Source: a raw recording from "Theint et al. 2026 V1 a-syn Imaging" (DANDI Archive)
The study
Lewy body dementias involve alpha-synuclein aggregates in cortical neurons and impaired visual perception. Thy1-jRGECO1a mice received alpha-synuclein pre-formed fibrils, which seed such aggregates, or a control solution in primary visual cortex (V1), and were imaged awake through a cranial window over the following months.

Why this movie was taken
It is one of many recordings collected to compare spontaneous and visually evoked activity; it was not chosen for what it shows and may be uneventful. Awake head-fixed mouse 324, upper layers of V1, 2 months after injection; fibrils or control is not stated. jRGECO1a brightens in neurons and their processes when they fire; it does not report aggregates. Left: fluorescence. Right: same field, rise above each pixel's 30th percentile in the clip (dF/F, black 0%, white +60%); its faint flickering grain is photon noise. By protocol, gratings in one of 8 directions were shown to the opposite eye for 1 s, with 3 s of gray between; onset times and directions are unknown. 150 frames, 0.4 s apart (4 raw frames averaged), 0 to 59.6 s, an excerpt of a longer recording. Pixels 1.1 µm. Rigidly aligned and smoothed; motion in depth remains, bleaching uncorrected.

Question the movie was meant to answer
Which neurons or processes change in fluorescence while gratings are shown, when, and how strongly?

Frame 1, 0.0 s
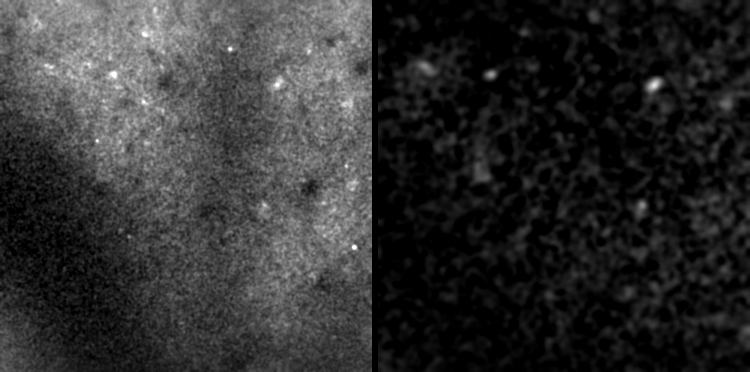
This is the upper cortex of an awake mouse's V1, where excitatory neurons expressing jRGECO1a lie in a felt of dendrites and axons. When a neuron spikes, calcium enters through voltage-gated channels, binds the sensor and brightens it within tens of milliseconds. In Thy1-jRGECO1a V1 the signal then halves in roughly 0.1–0.2 s [PMC6181368, anesthetized mice], so a brief burst can come and go within one or two 0.4 s frames. In mouse V1, many such cells respond selectively to grating direction, so a 1 s grating should recruit a sparse subset, against spontaneous firing and arousal-driven activity. The movie asks which elements respond; it cannot show whether alpha-synuclein aggregates are present.

At this moment activity is sparse. The diffuse glow is mostly neuropil, with few somata resolved. The dark round gaps are probably vessels or unlabelled cells, and the broad dim flank is probably shadowed by a surface vessel. One compact element, soma-sized or a short stretch of dendrite, is clearly above its baseline, with two weaker ones across the same upper part of the field and a faint, tapering patch deeper in it. Several sharp bright puncta show no matching rise, so they are probably sensor trapped in lysosomes, as reported in this mouse line [PMC6181368], or autofluorescent lipofuscin. With onset times unknown, these signals could be evoked, spontaneous or already decaying.

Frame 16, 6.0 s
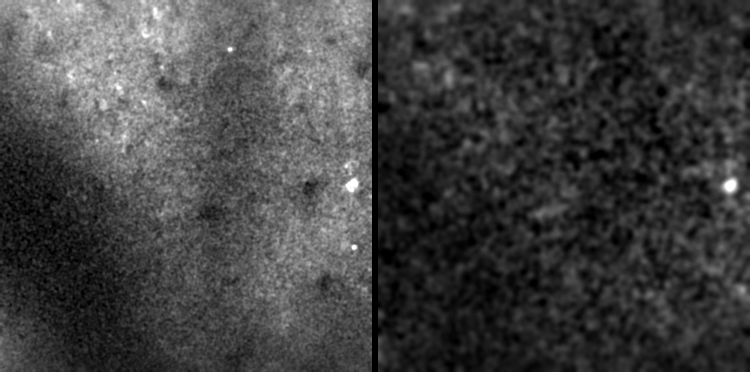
V1 goes through one wave of broad neuropil activity followed by strong firing of a few cells, and a second wave is now starting. The upper-field element active at 0 s falls back by 0.8 s, consistent with calcium clearance after a short burst. At 1.6 s a soma with a tapering dendrite rises at the upper edge as the neuropil begins to brighten. The neuropil peaks at 2.0 s, about 8% above its baseline. Two soma-sized elements near the dim flank then climb and both saturate at 60% or more at 2.8 s. One drops sharply by 3.2 s, while the other fades by 3.6 s.

After a near-silent interval, broken by a few weak elements, the neuropil brightens again at 6.0 s, by about 10%. With it, a soma-sized neuron at the margin opposite the flank also reaches at least 60%, while its neighbours stay quiet.

The 4 s spacing of the two neuropil peaks matches the grating cycle, so they may reflect shared visual input to many fine processes, but two instances are not enough to exclude arousal or motion in depth. Two sharp puncta stay constant throughout, which supports trapped sensor or lipofuscin for those.

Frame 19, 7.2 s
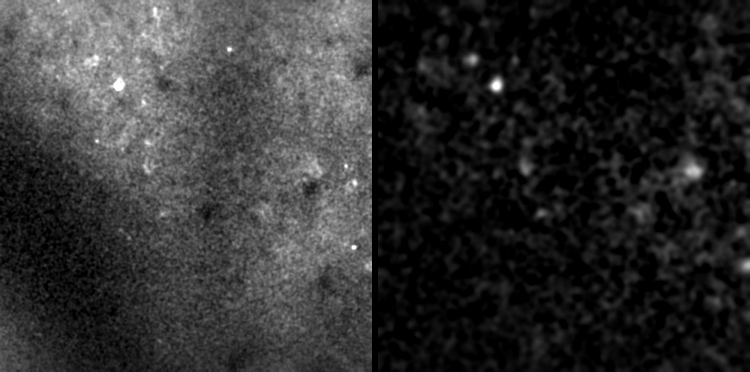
V1 hands activity from one cell to others within about a second. The neuron that peaked at 6.0 s, at the margin opposite the dim flank, stays saturated at 6.4 s, falls at 6.8 s and is near baseline by 7.2 s, as expected when firing stops and calcium is pumped out. As it decays it looks ring-like, which suggests a soma whose nucleus excludes the sensor.

Two elements in the upper tissue near the flank rise together at 6.8 s. One fades within a frame, while the other climbs to at least 60% at 7.2 s as a weaker neighbour joins. An element lower on the opposite margin is brightest at 6.8 s, and a broader patch beside a dark gap rises at 7.2 s, perhaps a defocused soma or dendrite.

Meanwhile the neuropil dims, so shared input has probably waned while single cells fire, possibly spontaneously or late after a grating. A small depth shift could contribute, though two sharp puncta hold steady.

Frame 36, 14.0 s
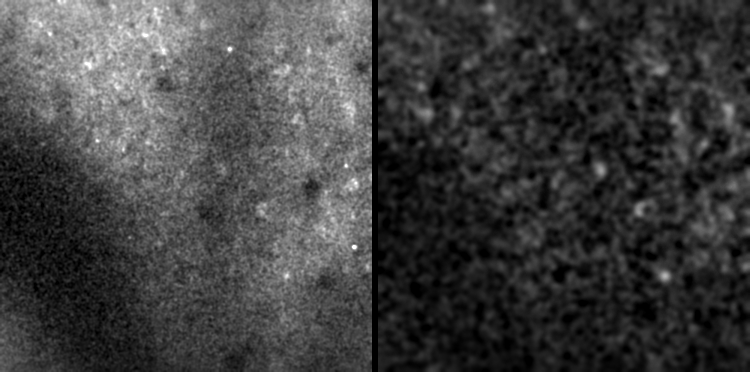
V1 fires in scattered cells between two neuropil waves and then becomes broadly active again. Neuropil rises only weakly at 9.6–10.0 s, about 4%, first near the dim flank, and strongly at 14.0 s, about 10%. With 2.0 and 6.0 s, this fits the 4 s grating cycle, so shared visual drive to many fine processes is more plausible, though arousal could do the same.

Between these waves the strong element near the flank weakens but flares at 8.8 s and saturates again at 11.2 s. The patch beside the dark gap peaks one frame later, at 11.6 s, and another compact element opposite the flank peaks at 12.4 s and fades to a streak at 12.8 s. The first two may share input or stimulus preference, though their timing differs. At 13.2–13.6 s about six elements in the upper tissue light up, the strongest to nearly 60%, before the neuropil peaks. By 14.0 s they have lost their contrast, and weak, compact rises, one ring-like and so probably a soma, appear on the opposite side.

The dark gaps also change sharpness and one punctum comes and goes, so the plane may be moving in depth and revisiting the same structures. Steady bright puncta are therefore only a weak control against motion.

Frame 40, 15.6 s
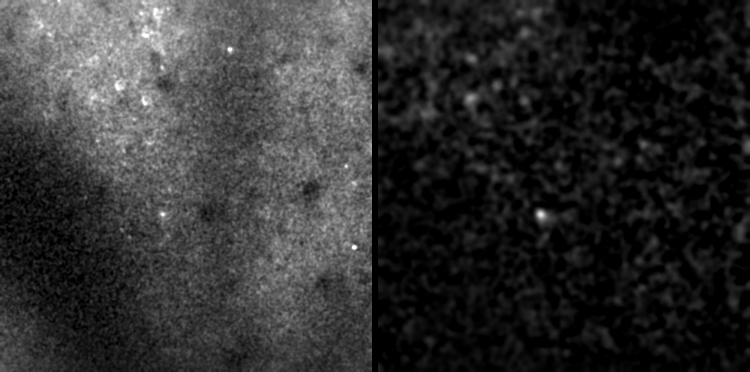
V1's broad neuropil activity loses about a third of its strength within 0.4 s of 14.0 s and wanes further by 15.2 s, while stronger signals appear in single cells. An element in the upper tissue beyond the flank rises at 14.4 s and another at the flank's edge at 14.8 s. By 15.2 s a cluster of about five is active, the strongest saturating at 60% or more. It falls steeply by 15.6 s, when a separate compact element nearer the field's middle rises. Two of the cluster look ring-like, so they are probably somata.

Broad neuropil followed about a second later by compact signals near the upper flank also occurred at 2.0–2.8 and 6.0–7.2 s, so fine inputs may lead a late spiking subset, but arousal could do the same. The strongest cell of the 15.2 s cluster and a ringed neighbour were, however, already moderately active at 13.6 s, so this group does not simply wait for the neuropil.

Motion in depth probably contributes: the two rings stay distinct at 15.6 s with little rise above baseline yet were not visible at 14.0 s, and one lower punctum weakens, returns and vanishes. The cluster's size as a firing ensemble is therefore uncertain.

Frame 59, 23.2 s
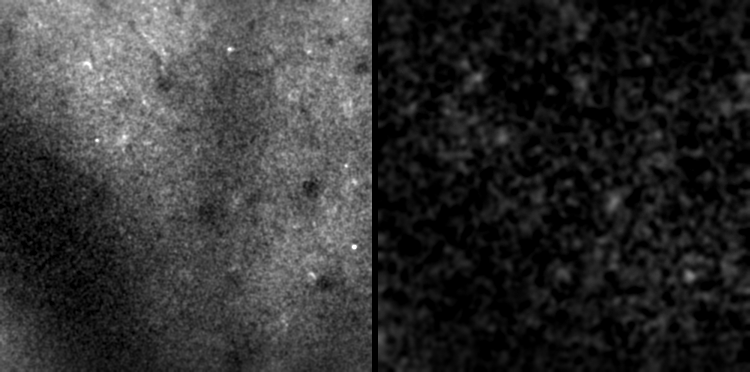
V1 moves its compact activity from the tissue near the dim flank to the opposite side, probably as different small groups of neurons fire. About six elements on the flank side are active at 16.8 s. By 18.0 s a different element leads there. At 18.4 s the neuropil rises broadly, about 5%, with a cluster of elements in the upper tissue opposite the flank. By 19.2 s a round, probably somatic flank-side element saturates at 60% or more while two weaker elements rise beside the lower dark gap on the opposite side. That side dominates at 20.8 s, with one element near 60% and a patch of raised neuropil.

At 22.0 s the neuropil is raised again, by about 6%, so both waves fit the 4 s grating cycle. With it fires the same margin soma that saturated at 6.0 s, now 16 s or four cycles later. It may prefer particular gratings, but two matches could be chance.

By 23.2 s V1 has only weak signals, so the compact burst that followed neuropil by about 1.2 s at 7.2 and 15.2 s does not recur, weakening my suggested sequence. An element beside the gap appears at 19.2, 20.8 and 23.2 s but not 22.0 s, through repeated firing or motion in depth.

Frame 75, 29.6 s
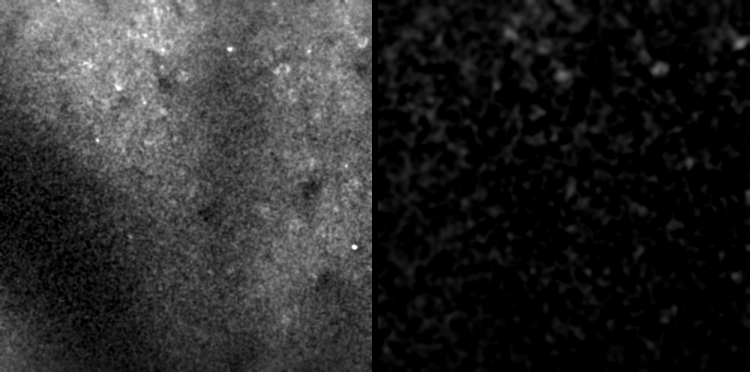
V1 falls silent, becomes broadly active once and falls silent again, with sparse firing around both troughs. At 23.6–24.0 s activity drops across the whole field, to the lowest level so far. Two elements in the flank tissue then brighten one after the other, at 24.4 and 25.2 s. Neuropil rises broadly at 26.4 s, about 7%, alongside several compact elements on the opposite side. This comes 4.4 s after the rise at 22.0 s, again roughly fitting the grating cycle.

The element beside the lower dark gap is strong at 27.2 s, disappears in the second trough at 27.6 s and returns at 28.4 s. The margin soma of 6.0 and 22.0 s fires at 28.0 s, when the neuropil is low, so not all its bursts fall in a neuropil wave. By 28.4 s about five separate elements on both sides are active. Most have faded by 29.6 s, when a ring-like, probably somatic element rises weakly opposite the flank. The scattered group may share preference or arousal, and its lag of about 2 s loosens my 1.2 s sequence further.

One ring-like cell beside the upper gap is weak at 27.6 s, strong at 28.4 s and fading at 29.6 s. Because it stays visible throughout, a real calcium transient is more likely, although the field-wide drop at 27.6 s could include motion in depth.

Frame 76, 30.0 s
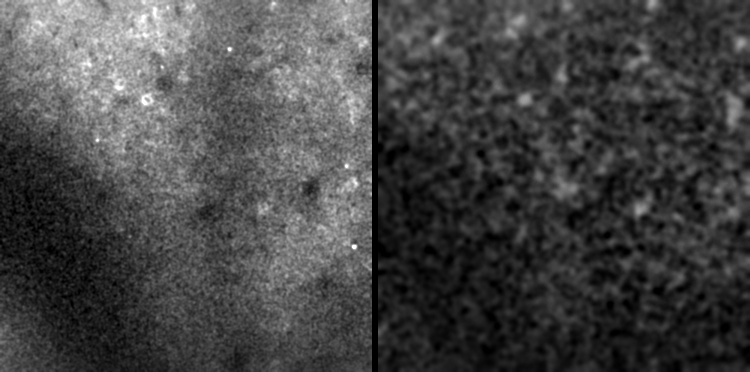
V1's neuropil brightens broadly within one 0.4 s frame, as if many fine processes receive input together. The rise is modest, strongest in the upper tissue and weak in the shadowed flank. It comes 3.6 s after the 26.4 s rise and 28 s, or seven grating cycles, after the one at 2.0 s, so locking to the gratings gains support. A compact element toward the middle of the side opposite the flank rises most clearly, and an elongated patch at that margin brightens too, perhaps a dendrite or several overlapping processes.

The focal plane probably shifts at the same moment. The ring-like element active at 29.6 s vanishes even from the fluorescence, while a sharp ring, probably a soma, appears beside the upper gap with only a moderate rise. Rings were likewise missing during the 14.0 s rise, so I gave the neuropil timing too much weight as evidence of visual drive: body or brain movement, perhaps itself stimulus-locked, could produce part of it.

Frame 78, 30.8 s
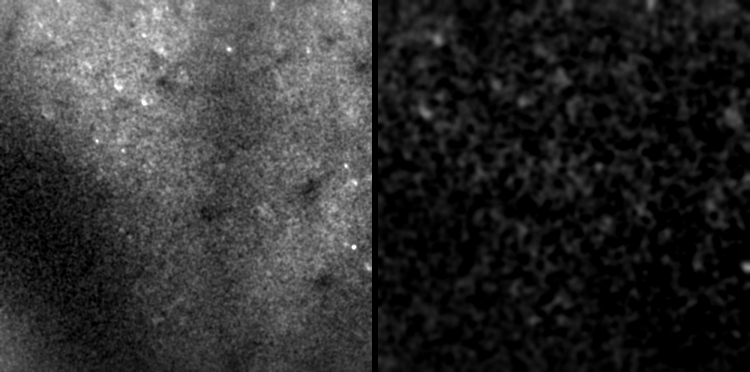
V1's broad neuropil activity breaks up into local signals and then largely ends within 0.8 s. At 30.4 s the general rise is already weaker, while the compact element that led at 30.0 s stays active and shows a short tapering extension, probably a dendrite running out of a soma or a bend in a single process. A patch of neuropil between the dark gap and the margin opposite the flank rises with it, and a compact element at that margin becomes the strongest signal, near 60%. This resembles the patch at 20.8 s and suggests input or firing confined to a small region.

By 30.8 s the patch and the tapering element are near baseline, the margin element has lost about half its rise, and two weak elements appear toward the flank. The neuropil falls by about 60% in 0.4 s, which calcium clearance can explain: in Thy1-jRGECO1a V1 the signal halves in roughly 0.1–0.2 s [PMC6181368]. The sharp ring by the upper gap also gives way to a compact spot, new puncta appear and the lower gap changes shape, so motion in depth may add to the dimming, but the fall's speed alone does not require it.

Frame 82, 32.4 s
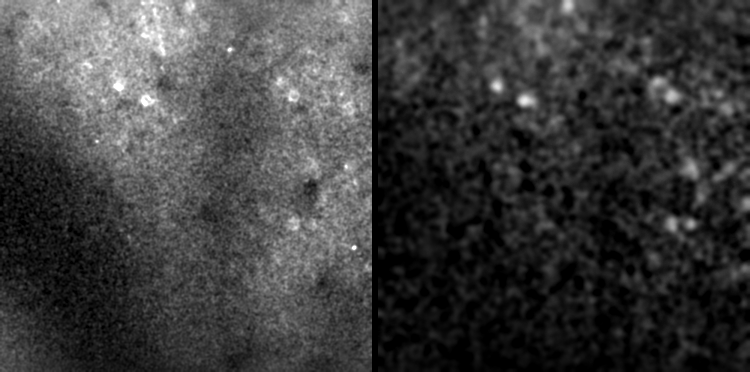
V1 falls almost silent and then becomes broadly active in a single 0.4 s step. From 30.8 to 32.0 s the neuropil dims to near baseline. Two compact elements then stand out at 32.0 s, one below the lower dark gap and a weaker one in the upper tissue opposite the flank. By 32.4 s each has an active neighbour, two strong elements light up near the flank, and the neuropil rises, most in the upper tissue. Such widespread recruitment could reflect shared visual input or arousal.

This rise comes only 2.4 s after the one at 30.0 s, off the 4 s rhythm, so the grating locking I favoured then is weaker.

Several of these elements now look like ring-shaped somata where compact spots or nothing showed before, and the lower gap sharpens. The plane has therefore probably moved into cell bodies, perhaps as the mouse moved, so real firing and displacement cannot be separated in this step.

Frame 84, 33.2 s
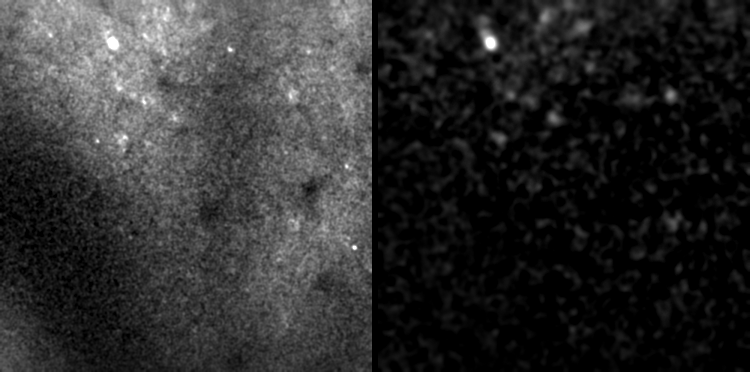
V1 winds down the broad activity of 32.4 s over about 0.8 s while one neuron near the dim flank becomes strongly active. The neuropil roughly halves in each 0.4 s step, and the pair below the dark gap fades at 32.8 s and is almost gone by 33.2 s. Like the fall at 30.8 s, this is slow enough for calcium clearance. In the pair opposite the flank, one member drops out at 32.8 s while its partner stays strong before fading, so the two probably fire independently.

Above the earlier flank pair, a ring-shaped, probably somatic element rises to about 40% at 32.8 s and saturates at 60% or more at 33.2 s, suggesting a spike burst in one cell, perhaps late after shared input or spontaneous. It lies where a round element saturated at 19.2 s, so it is probably the same cell firing again. It now looks filled rather than ringed. Strong calcium signal could blur the ring, but other rings also lose definition and new spots appear near the flank, so the plane may have moved off its nucleus, adding to the apparent rise.

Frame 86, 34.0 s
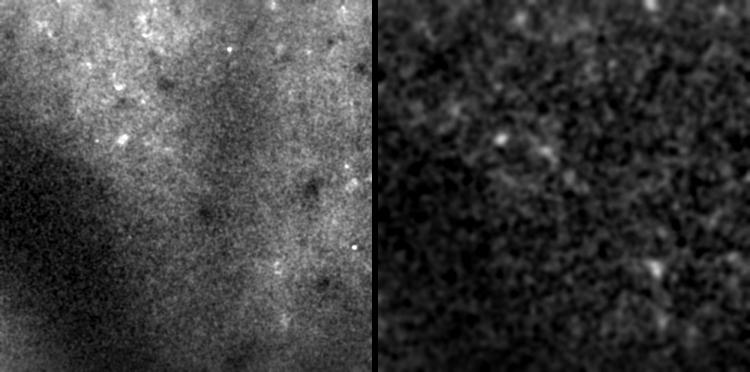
V1's neuropil brightens broadly again while the strong flank neuron fades and different cells take over. Its signal falls from at least 60% to about 35% at 33.6 s and is near baseline by 34.0 s. This is well within the speed of calcium clearance in this mouse line, and the same cell faded in similar steps after 19.6 s, so a spike burst at 33.2 s is a sufficient explanation.

The neuropil rises steeply at 33.6 s, before compact signals strengthen, and peaks at 34.0 s, about 9% above baseline. With 22.0, 26.4 and 30.0 s, this restores the roughly 4 s rhythm; 32.4 s may be an extra, arousal- or motion-related event. By 34.0 s a compact element lower along the flank, a neighbour toward the middle and a pair near the lower dark gap are moderately active.

New dark round gaps and a thin dark line, perhaps a capillary, also appear, and even the shadowed flank brightens at 33.6 s. Some of that contrast is expected when neuropil glows around unlabelled vessels, but motion in depth may again accompany the apparent visual drive.

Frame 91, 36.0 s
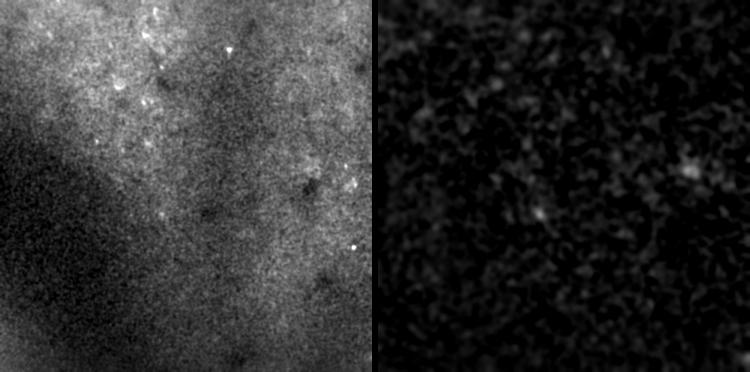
V1's neuropil winds down over about 0.8 s after 34.0 s, and activity narrows to a few cells. One member of the pair near the lower dark gap is clearest at 34.4 s, as a small ring that is probably a soma, and then fades.

A compact element beside the dark gap opposite the flank follows the most transient-like course: it appears at 34.4–34.8 s, is strong at 35.2 and 35.6 s and weakens at 36.0 s. This fits a spike burst followed by calcium clearance. It lies where the broader patch rose at 7.2 and 11.6 s, so the same cell or process probably fires repeatedly. It peaks about 1.6–2 s after the neuropil rise began at 33.6 s, so a late response to shared input or spontaneous firing could explain it. The gap also sharpens at 35.2 s, so motion in depth may contribute.

At the upper edge, the soma with a tapering dendrite seen at 1.6 s rises moderately, peaking at 35.2 s. Two flank-side elements rise only at 35.6 s, too briefly to separate firing from displacement.

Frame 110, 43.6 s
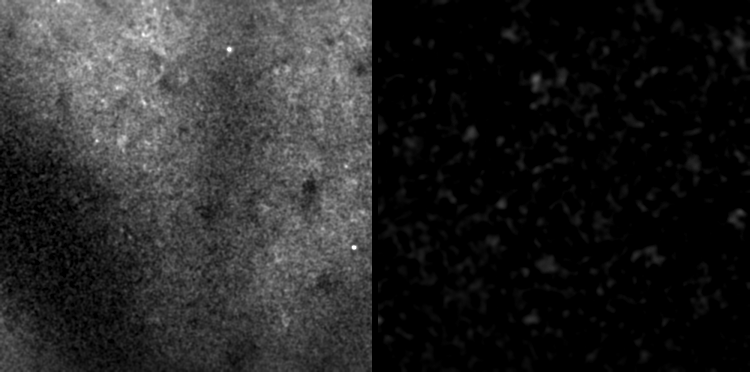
V1 repeats its broad neuropil activity at 38.4 and 42.4 s, each time followed within about 0.8 s by a fall. These moments extend the series from 22.0, 26.4, 30.0 and 34.0 s, so time-locking near 4 s is now stronger, though stimulus-locked movement could share that rhythm. Before them, at 36.4 s, the cell beside the upper gap flares briefly, and the upper-edge soma with its dendrite rises to about 50–60% three times, at 36.8, 38.0 and 39.2 s, as if it bursts repeatedly.

At 38.4 s the margin soma reaches at least 60%, again 16 s after its burst at 22.0 s, as that one was 16 s after 6.0 s. Three neuropil waves with the same cell suggest visual drive, perhaps a preferred grating, but its burst at 28.0 s does not fit. It is quiet by 40.0 s, when neighbours near the flank are active. One stays raised from 39.6 to 41.2 s, dips and rises again at 42.4 s, longer than a single jRGECO1a transient, so it probably fires repeatedly. Its upper neighbour peaks at 40.8 s, then fades as another saturates at 42.4 s, so they do not fire as one unit.

By 43.6 s nearly everything is silent. Clearance can explain much of this, but rings and puncta also vanish from the fluorescence, so the plane may have moved too.

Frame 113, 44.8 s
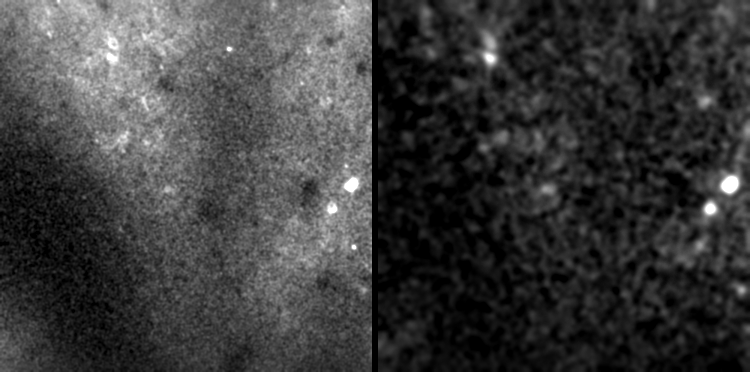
V1 comes out of near-silence when two neighbouring elements between the dark gap and the margin opposite the flank become strongly active. Both are inactive at 43.6 and 44.0 s, rise together at 44.4 s, the larger more strongly, and reach at least 60% by 44.8 s. The larger looks ring-like at 44.4 s and then filled; it is the margin soma that fired at 6.0, 22.0, 28.0 and 38.4 s, now 6 s after its last burst. Because jRGECO1a brightens within tens of milliseconds, this two-step climb suggests continued spiking, perhaps from shared input. Its partner did not fire strongly with it before.

The neuropil rises broadly but modestly only at 44.8 s, about 8%, alongside an adjacent pair near the upper flank, one strong and one weaker. Here compact activity leads the neuropil, opposite to my earlier sequence. The rise also comes 2.4 s after 42.4 s, off the 4 s rhythm like 32.4 s, so arousal or spontaneous firing is plausible.

Faint rings seen at 44.0 s vanish by 44.4 s, so motion in depth may add to these rises, although the gap stays recognisable.

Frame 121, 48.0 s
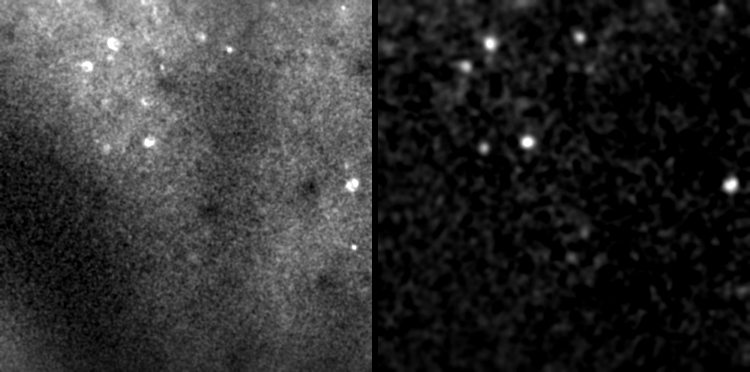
V1 holds its neuropil raised for about 1.6 s from 44.8 s and then hands activity to a few strongly firing cells. The neuropil peaks at 46.0 s, about 13% above baseline and the strongest so far, 3.6 s after 42.4 s and so again near the 4 s rhythm. It drops by 46.8 s, rises briefly at 47.2 s and is low by 48.0 s. By 47.6 s about four elements are active on the flank side, two of them saturated, and by 48.0 s a fifth, ring-like and probably a soma, has strengthened beside them. This delay of about 1.6 s resembles earlier cycles, but without a silent interval.

The margin soma weakens to about 37% at 46.8 s, then jumps to at least 60% at 47.2 s and stays near that level at 48.0 s. It remains visible throughout, so a second, prolonged spike burst is plausible. Its partner weakens but stays active to 46.4 s and does not return, so their shared rise at 44.4 s was not fixed coupling.

The upper-edge soma with its dendrite is also active at 45.6–46.4 s. It stands out only then, and one flank element seen at 45.2 s vanishes and reappears at 47.6 s, so the plane may have moved away and back, contributing to both phases.

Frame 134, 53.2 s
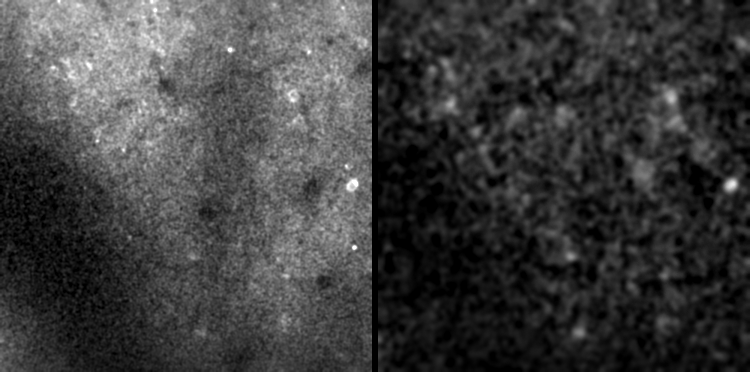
V1 ends the strong firing of 48.0 s within about a second and returns to broad neuropil waves separated by near-silence. At 48.4 s one more element near the upper flank saturates at 60% or more while the others fade, and most compact flank signals are gone by 48.8 s. Neuropil is raised slightly then, and clearly at 50.4 and 53.2 s. The rise at 50.4 s fits the 4 s rhythm, but that at 53.2 s comes only 2.8 s later. No flank burst is visible at 51.6 or 52.4 s, so neuropil activity does not reliably lead cell firing.

The margin soma is still strong at 48.4 s, falls from 48.8 s, nearly vanishes at 51.6–52.4 s and rises again at 52.8 and 53.2 s, probably through another spike burst. At one site in the upper tissue opposite the flank, a spot, a streak and then a ring appear only with the broad rises, suggesting that the plane crosses parts of one cell. In the quiet frames, tissue near the flank drops below baseline more uniformly than the opposite side, so tilt or depth movement probably exaggerates the silence.

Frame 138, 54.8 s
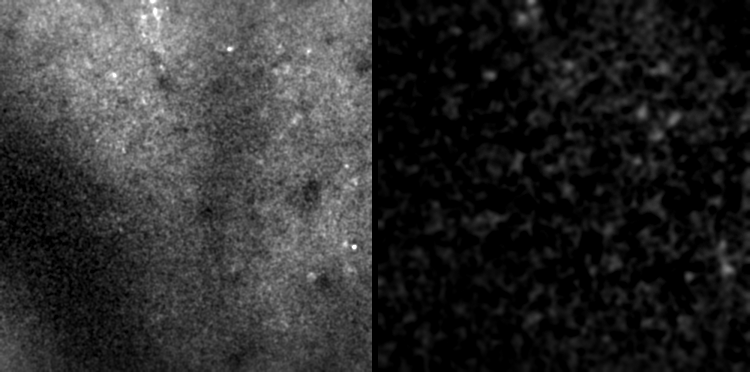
V1's neuropil brightens broadly once more and then falls almost silent. The rise of 53.2 s has only partly faded by 53.6 s when a larger one follows at 54.0 s, about 13% above baseline and 3.6 s after 50.4 s. The roughly 4 s rhythm therefore continues, and 53.2 s may be an extra event rather than a break in it.

At the extreme upper edge an element saturates near 60% at 54.0 s, and the soma with a tapering dendrite just inside it follows, strongest at 54.4 s, when its process lights up too and the neuropil is already dimming. The edge element may be part of the same cell or a neighbour. The soma's separate timing favours a spike burst in this cell, late in the shared input or independent of it.

The margin soma weakens by 53.6 s but stays visible as a ring until 54.4 s, as expected from partial calcium clearance after a burst. By 54.8 s, however, it has vanished, the upper-edge cell is reduced to puncta and the upper-middle gap sharpens, so the plane has probably shifted and deepened the apparent silence.

